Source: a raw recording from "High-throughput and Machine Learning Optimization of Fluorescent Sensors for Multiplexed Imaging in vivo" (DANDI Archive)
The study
The project optimizes genetically encoded calcium indicators and asks how well they report neuronal activity in living mice. Neurons in primary visual cortex express one green or red sensor, and several fields and depths per mouse are filmed by two-photon microscopy. Red sensors are filmed during drifting-grating visual stimulation, green ones during spontaneous activity.

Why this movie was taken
It is one recording of many, not chosen for its content. It shows mouse C3 (about 90 days old), imaging site 3, field 2, excited at 1100 nm. Neurons express jRCaMP1b, a red indicator that brightens as calcium rises with firing. Left: fluorescence in gray. Right: change from baseline (dF/F) in the same field, from -3.5% (black) to +16.3% (white), against each pixel's 25th percentile in this clip; it is smoothed in space and over 3 frames, and its fine flickering grain is noise. The clip is a 59.6 s excerpt: 150 frames about 0.4 s apart, each averaging 12 raw frames (30 per s), so fast events are blurred. Motion and bleaching are not corrected. Depth, spatial scale, and the times and directions of the gratings are not given.

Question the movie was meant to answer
Does jRCaMP1b fluorescence change in this field during visual stimulation, and if so where, when and by how much?

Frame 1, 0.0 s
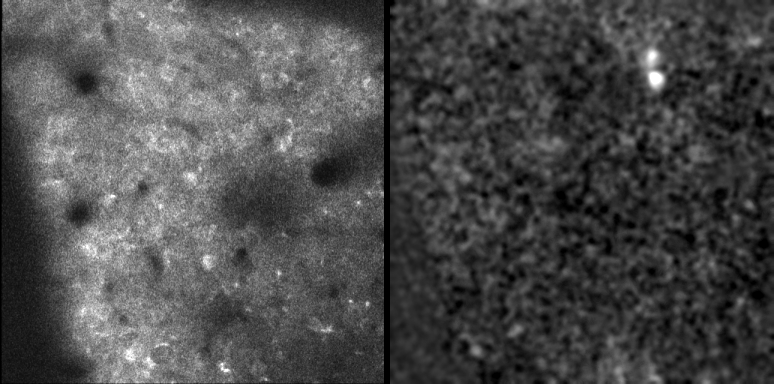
This is the visual cortex of a living mouse, where neurons carry jRCaMP1b in their cell bodies, dendrites and axons. When a neuron spikes, voltage-gated channels admit calcium. The sensor's calmodulin domain binds it and the protein brightens, then dims as pumps and buffers bring calcium back down. In other work many V1 neurons prefer particular grating orientations or directions, so drifting gratings should drive different subsets in turn. The experiment asks whether this sensor reveals such responses here.

Much of the resting fluorescence comes from a mottled felt of neuropil, with a few brighter small structures that may be somata, processes or bright deposits. Few cell bodies stand out clearly. The sharp dark holes are probably blood vessels, which contain no sensor, and the broader dim patches may be vessel shadows. The dark margins are either poorly labelled or shaded by large vessels.

Most of the tissue is near baseline, its dF/F mostly noise. The exception is a pair of neighbouring compact spots in the upper part of the tissue, the lower one near or above the top of the scale. Calcium is probably already raised there, in two small cells or two parts of one neuron. Because the clip starts mid-event, its onset, and any link to a grating, cannot be known.

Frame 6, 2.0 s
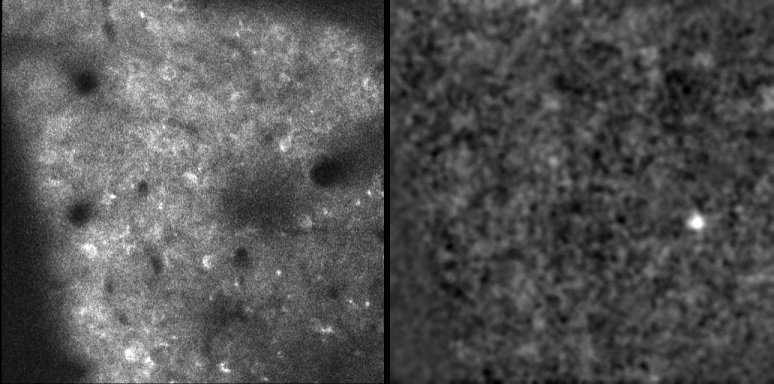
The first active pair falls silent while a different neuron probably starts to fire. In the pair, the upper spot dims first. The lower one stays near the top of the scale until about 0.8 s, then drops steeply, and both are near baseline by 2.0 s. Spiking has probably stopped, so pumps are clearing calcium and jRCaMP1b is releasing it. The staggered fading fits two cells with different firing, or two compartments of one neuron clearing calcium at different rates.

As the pair fades, a compact spot appears beyond the large vessel at about 1.6 s and reaches the top of the scale by 2.0 s. A faint ring-like body now shows there in the raw fluorescence, probably a soma filling with calcium. Smoothing may place its onset slightly early. Neuropil starts to brighten at the same time, from baseline to about 1.5%, so many axons and dendrites may be joining in. Vessels and fine structures stay in register, which argues against motion. This handover could reflect a grating change engaging a differently tuned cell, but spontaneous firing would look the same.

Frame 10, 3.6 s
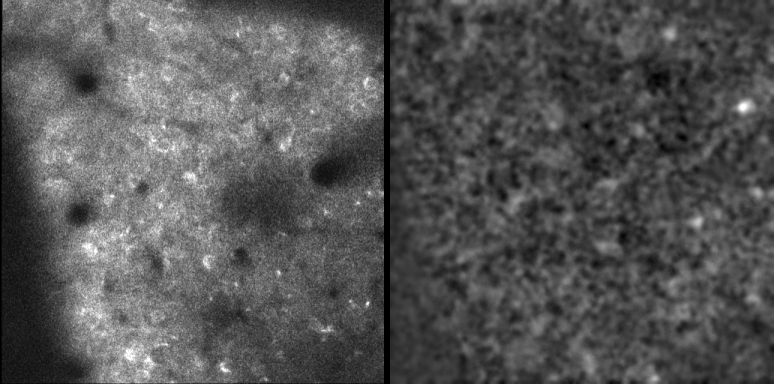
The neuron beyond the large vessel passes the peak of its calcium transient while a different site, near the tissue edge on the far side of that vessel, begins one. The first cell stays at the top of the scale from 2.0 to about 3.2 s, then drops to roughly 11% by 3.6 s. Its ring-like body also dims in the raw fluorescence, supporting a real change in a soma. Firing has probably slowed, letting calcium clear. A faint arc beside it at 2.4 to 3.2 s may be a neighbouring cell or process, but it is weak.

The new site appears at about 2.8 s and is still brightening at 3.6 s, probably because further spikes keep adding calcium. Another small site near the top of the tissue rises more weakly. Neuropil jRCaMP1b climbs to about 2.3% above baseline at 2.4 s and holds near 2%, so these bursts ride on a small shared rise of many axons and dendrites. A grating could drive both the shared rise and the tuned cells, as could spontaneous activity.

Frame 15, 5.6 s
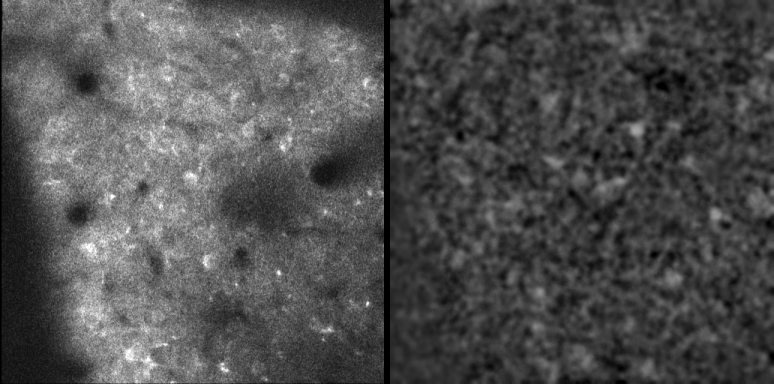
The neuron or process near the tissue edge ends its calcium transient. It stays bright until 4.0 s, then fades over more than a second and is almost lost in the noise by 5.6 s. Firing has probably slowed or stopped. The decline is slower than jRCaMP1b's half-decay of about 0.5 s after a grating ends in other V1 work (PMC4846379), so a little firing may continue as it fades. The weaker site near the top of the tissue fades sooner.

On the other side of the large vessel, a small structure near the field edge peaks at about 4.0 to 4.4 s and is largely gone by 5.2 s. The soma beyond the vessel, active since 2.0 s, holds a plateau near 10% until 4.8 s and then fades, while a small neighbour on a bright punctum is weakly raised. That plateau suggests continued firing for about three seconds. The tissue shows no measurable shift, so movement is unlikely to explain these changes.

By 5.6 s a weak spot beside a small vessel coincides with a faint round body in the raw fluorescence, possibly a soma starting to fire. Neuropil has sunk back from about 2% to about 1%. Without grating times, this lull cannot be tied to the stimulus.

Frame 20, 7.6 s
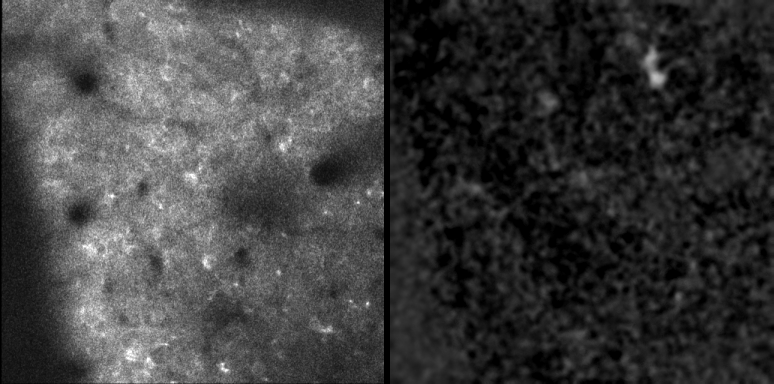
The neurons of this field turn active together: several sites carry calcium transients that overlap rather than follow one another. The faint round body beside the small vessel peaks at about 6.0 s and fades by 6.8 s, supporting the earlier reading of a soma firing briefly. From about 6.0 to 6.4 s a compact pair in the upper tissue lights up, the upper spot reaching the top of the scale first and the lower by 6.8 s. Both then dim, the lower lasting longer. This is the pair active at the start, so its activity has recurred. Three weaker sites also rise; one, broad and soma-like, outlasts the other two.

Neuropil jRCaMP1b rises to about 2% at 6.4 s and by 7.6 s has fallen to about 1.5% below baseline. The margin looks flat mainly because dim pixels are damped in the dF/F, so it is a poor control. Fine structures stay in place and keep their contrast, so quieter axons and dendrites explain the dip better than a focal shift. A shared grating could recruit these cells together, as could spontaneous activity.

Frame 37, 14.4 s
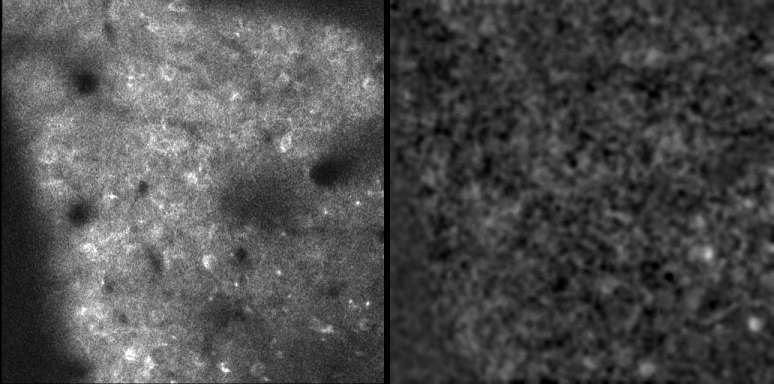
The neuropil across this field probably undergoes a shared calcium rise, as many axons and dendrites become active together, and then clears it. jRCaMP1b recovers from the earlier dip by 8.8 s and climbs above baseline by 10.0 s. It peaks near 10.8 s, by about 4.5% over much of the tissue, and is back near baseline by 13.6 s. The rise is uneven, strongest along one side of the labelled tissue and toward its lower centre, and brighter tissue gains more fluorescence than dim tissue. Stray light from a screen would add about equally everywhere, so it cannot be the main cause. A grating, or a surge in arousal, could drive it. The tissue stays in register and equally sharp, so a focal shift is unlikely. The peak comes 8.4 s after the smaller one at 2.4 s.

Individual sites also fire. The upper pair fades. The soma below the large vessel that fired at 2.4 s is again at the top of the scale from 10.0 to 10.8 s, early in the shared rise. A probable soma beside that vessel stays raised from about 10.4 to 13.2 s, a sustained response. A compact site near the field edge, bright at 8.8 s, is active again at 14.4 s.

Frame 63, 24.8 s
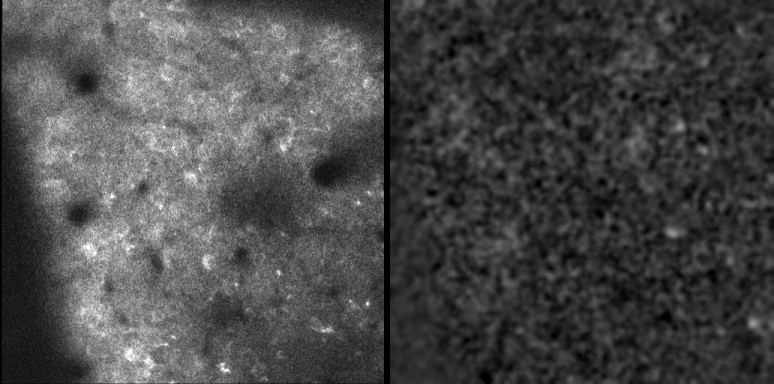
The network enters another shared episode, with individual neurons firing strongly as neuropil calcium probably rises. Before it, the upper member of the recurrent upper-tissue pair brightens alone to about 10% at 14.4 to 16.4 s while its partner stays flat, and a site near the tissue edge is raised near 17 s. Neuropil sinks to about 2% below baseline at 16.8 s, then rises to about 3% above it by 18.4 s. The soma below the large vessel reaches the top of the scale for the third time, from 17.6 to 19.2 s. It is joined by a site beside a vessel at the opposite tissue edge, a weaker soma-like site between them, and one in the upper tissue.

The soma fades by 20.8 s and the opposite-edge site by 21.2 s, while the soma-like site remains raised to about 22.0 s. Longer firing or slower clearance could explain its persistence. At 22.4 to 22.8 s the lower member of the upper pair fires without the upper one, so the two are probably separate cells or independently driven compartments. The compact edge site of 14.4 s is weakly raised again near 24.4 s.

The shared peaks at about 2.4, 10.8 and 18.4 s are roughly 8 s apart, as a regular stimulus cycle would give, although rhythmic spontaneous activity remains possible. The tissue shows no measurable shift or loss of sharpness.

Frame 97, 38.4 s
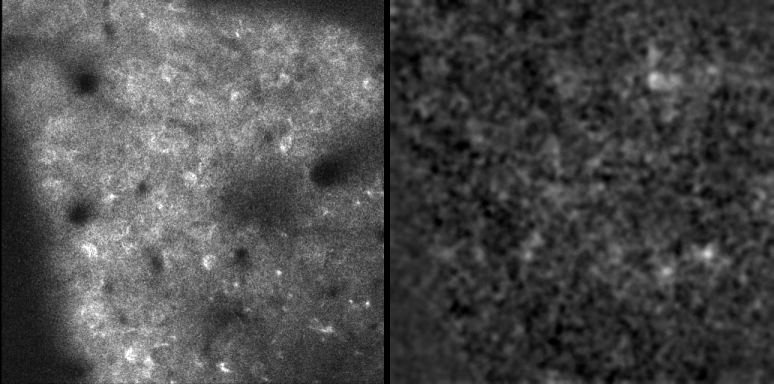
The network goes through two more shared calcium rises, with the upper-tissue pair firing between them. Neuropil jRCaMP1b climbs to about 3% by 26.4 s as many sites light up together. The strongest is a compact site below the large vessel's shadow. It is at or near the top of the scale from 26.0 to 29.6 s and gone by 30.4 s, a sustained response that fits prolonged drive better than one brief burst.

As it ends, the upper pair starts near 30.0 s. Both parts are off the top of the scale at 30.8 s, with a thin process running from the upper spot. They remain strong at 31.6 s, then fade over 32.4 to 33.2 s as calcium clears. In the raw fluorescence the lower part is a round soma and the upper one looks like a process. Each has also fired without the other, so they are probably separate units sharing a drive. A rise returns there at 38.4 s.

Another small site fires around 33.2 to 33.6 s, before neuropil peaks about 3% up at 34.4 s, 8 s after the last peak, and recovers by 37.6 s. The punctum near the field edge that fired at 4.4 s then exceeds the scale from about 35.6 to 37.2 s and fades by 38.4 s, fitting a bouton or dendritic segment. A possible soma below the large vessel peaks near 36.4 s, and two other sites there, one of them active at 14.4 s, are raised at 38.4 s. The regular 8 s spacing favours repeated gratings over unrelated bursts.

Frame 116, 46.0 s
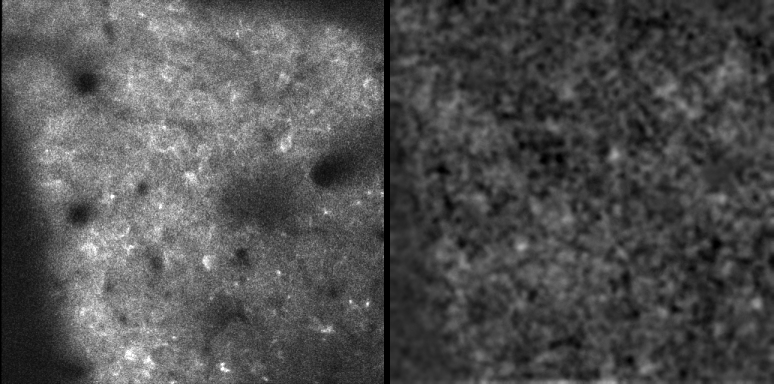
The upper-tissue pair bursts again, and then the network probably goes through another shared calcium rise. The lower part of the pair is at the top of the scale from 39.2 to 41.2 s and the upper part from about 40.0 to 40.4 s, with a smaller spot just below near 39.2 s. Their joint activation shows a shared drive, although each has also fired alone. By 40.8 s several separate sites have joined, including one close to the labelled tissue's edge.

At 42.4 s the pair has largely faded. Another compact site, probably a soma or process, is now brightest, at the top of the scale from 42.0 to 42.8 s. Neuropil jRCaMP1b has risen from slightly below baseline at 39.2 s to about 4% above it at 42.4 s. The neuropil signal falls to about 2% by 44.0 s, rises patchily to about 3% at 44.8 s and is about 1% at 46.0 s, with only weak sites left.

This peak comes 8 s after the one at 34.4 s, and the pair again fired in the interval before it, as at 30.8 s. A repeating grating cycle that recruits distinct cells and neuropil in different parts of the cycle would give this order; periodic arousal is less likely but possible. The tissue shows no measurable shift or defocus.

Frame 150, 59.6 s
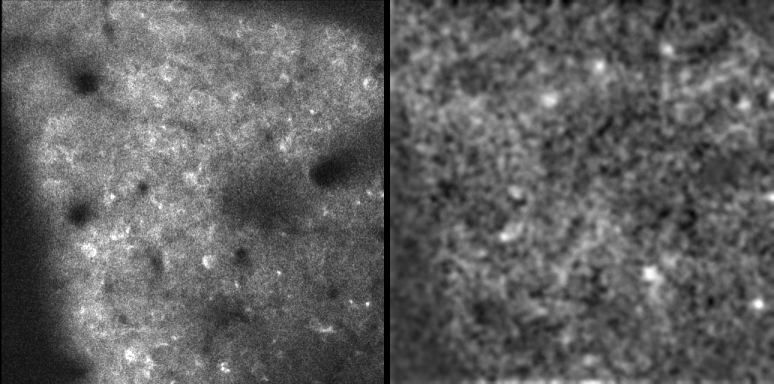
The network passes through two more strong shared calcium rises before the clip ends. Neuropil is lowest at about 47.2 s. The upper member of the recurrent pair then fires, at the top of the scale by 48.4 s, while its partner rises only weakly. At 48.4 to 48.8 s about ten sites across the tissue light up together as neuropil reaches about 3.5%. Neuropil dips slightly and peaks again near 4% at 50.4 s, 8 s after the rise at 42.4 s. The event at 48.4 s falls outside that rhythm, so it may be spontaneous or arousal-linked. A compact site beside the large vessel's shadow stays near the top of the scale from 50.4 to 51.2 s and fades by 54.4 s.

Most tissue then sinks slightly below baseline, lowest at 55.2 s, while the upper member of the pair again fires almost alone at 54.8 s. Neuropil jRCaMP1b recovers by 56.4 s and peaks near 5% at 58.4 s. A spot below the shadow nears the top of the scale, and a site farther toward the tissue edge, already raised at 56.8 s, strengthens. Several of these sites also lit up around 26 to 29 s, about 32 s earlier. Cells preferring a particular stimulus would respond this way if it returned. By 59.6 s neuropil has partly fallen, but many sites remain raised.

The main peaks near 2, 11, 18, 26, 34, 42, 50 and 58 s repeat every 8 s with none missing, which strongly suggests a timed stimulus, although no grating log is shown.

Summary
Neurons here carry jRCaMP1b, which brightens when spiking lets calcium in and dims as calcium is cleared. Compact somata or processes each burst for about one to four seconds, over a neuropil of axons and dendrites that swings together. Neuropil peaks near 2.4, 10.8, 18.4, 26.4, 34.4, 42.4, 50.4 and 58.4 s, by about 2 to 5%, so a shared rise comes every 8 s with none missing. Different sites join different rises. One soma below the large vessel fires at 2, 10 and 18 s and then stays quiet; another site holds a plateau from 26 to 30 s and returns at 58-60 s. An upper-tissue pair fires between the neuropil peaks, near 0, 7, 31 and 40 s together, with the upper part alone or nearly so at 15, 48 and 55 s and the lower alone at 22.8 s. One burst of many sites, at 48.4 s, falls outside the rhythm. The tissue stays in register and equally sharp throughout, so movement is not needed to explain the swings.

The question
Probably yes. jRCaMP1b changes throughout the field, by about 2-5% in neuropil and up to or beyond the +16.3% ceiling at compact sites, so their true peaks are unknown. Published jRCaMP1b work used 4 s blank then 4 s grating, eight directions five times, 320 s in all (PMC4846379); this recording's 9640 frames last 321 s. If it began with a blank, gratings came on at 1.2, 9.2, 17.2 s and every 8 s after. Neuropil peaks follow those times by 1.2-1.6 s, and three other fields of the same mouse rise at about the same point of the cycle counted from the start of their recordings. The stimulus log is still missing, so the link is inferred. The margin is a poor control, because its dF/F is damped and its raw signal rises in proportion. Additive screen light is ruled out as the main cause. A shared change in excitation or gain is not formally excluded, although the uneven spatial pattern repeats across cycles and single sites follow their own courses.

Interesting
First, active sites tend to recur after 32 s, for example those at 26-29 s again at 58-60 s. Mean site correlation at that lag is 0.45, against about 0.16 when the 8 s cycles are shuffled. Four trials is half of an eight-direction set, so if directions were shown in 45-degree steps these neurons would be responding to one orientation moving in opposite directions. I am fairly confident of the recurrence and less sure of the cause, as only 28 s of the clip overlap. The stimulus log would test it.

Second, the upper pair keeps the opposite phase. It usually starts about 1 s after the inferred end of a grating and is mostly quiet during gratings. It could be driven by stimulus offset or released from suppression by gratings. My confidence in the phase is good and in the mechanism low. Varying the blank length would separate an offset response from a preference for blank screen.

Third, the two parts of the pair separate repeatedly, which favours a soma and a neighbouring process of another cell sharing a drive, or compartments with separate inputs. Sparse labelling or volumetric imaging would tell.

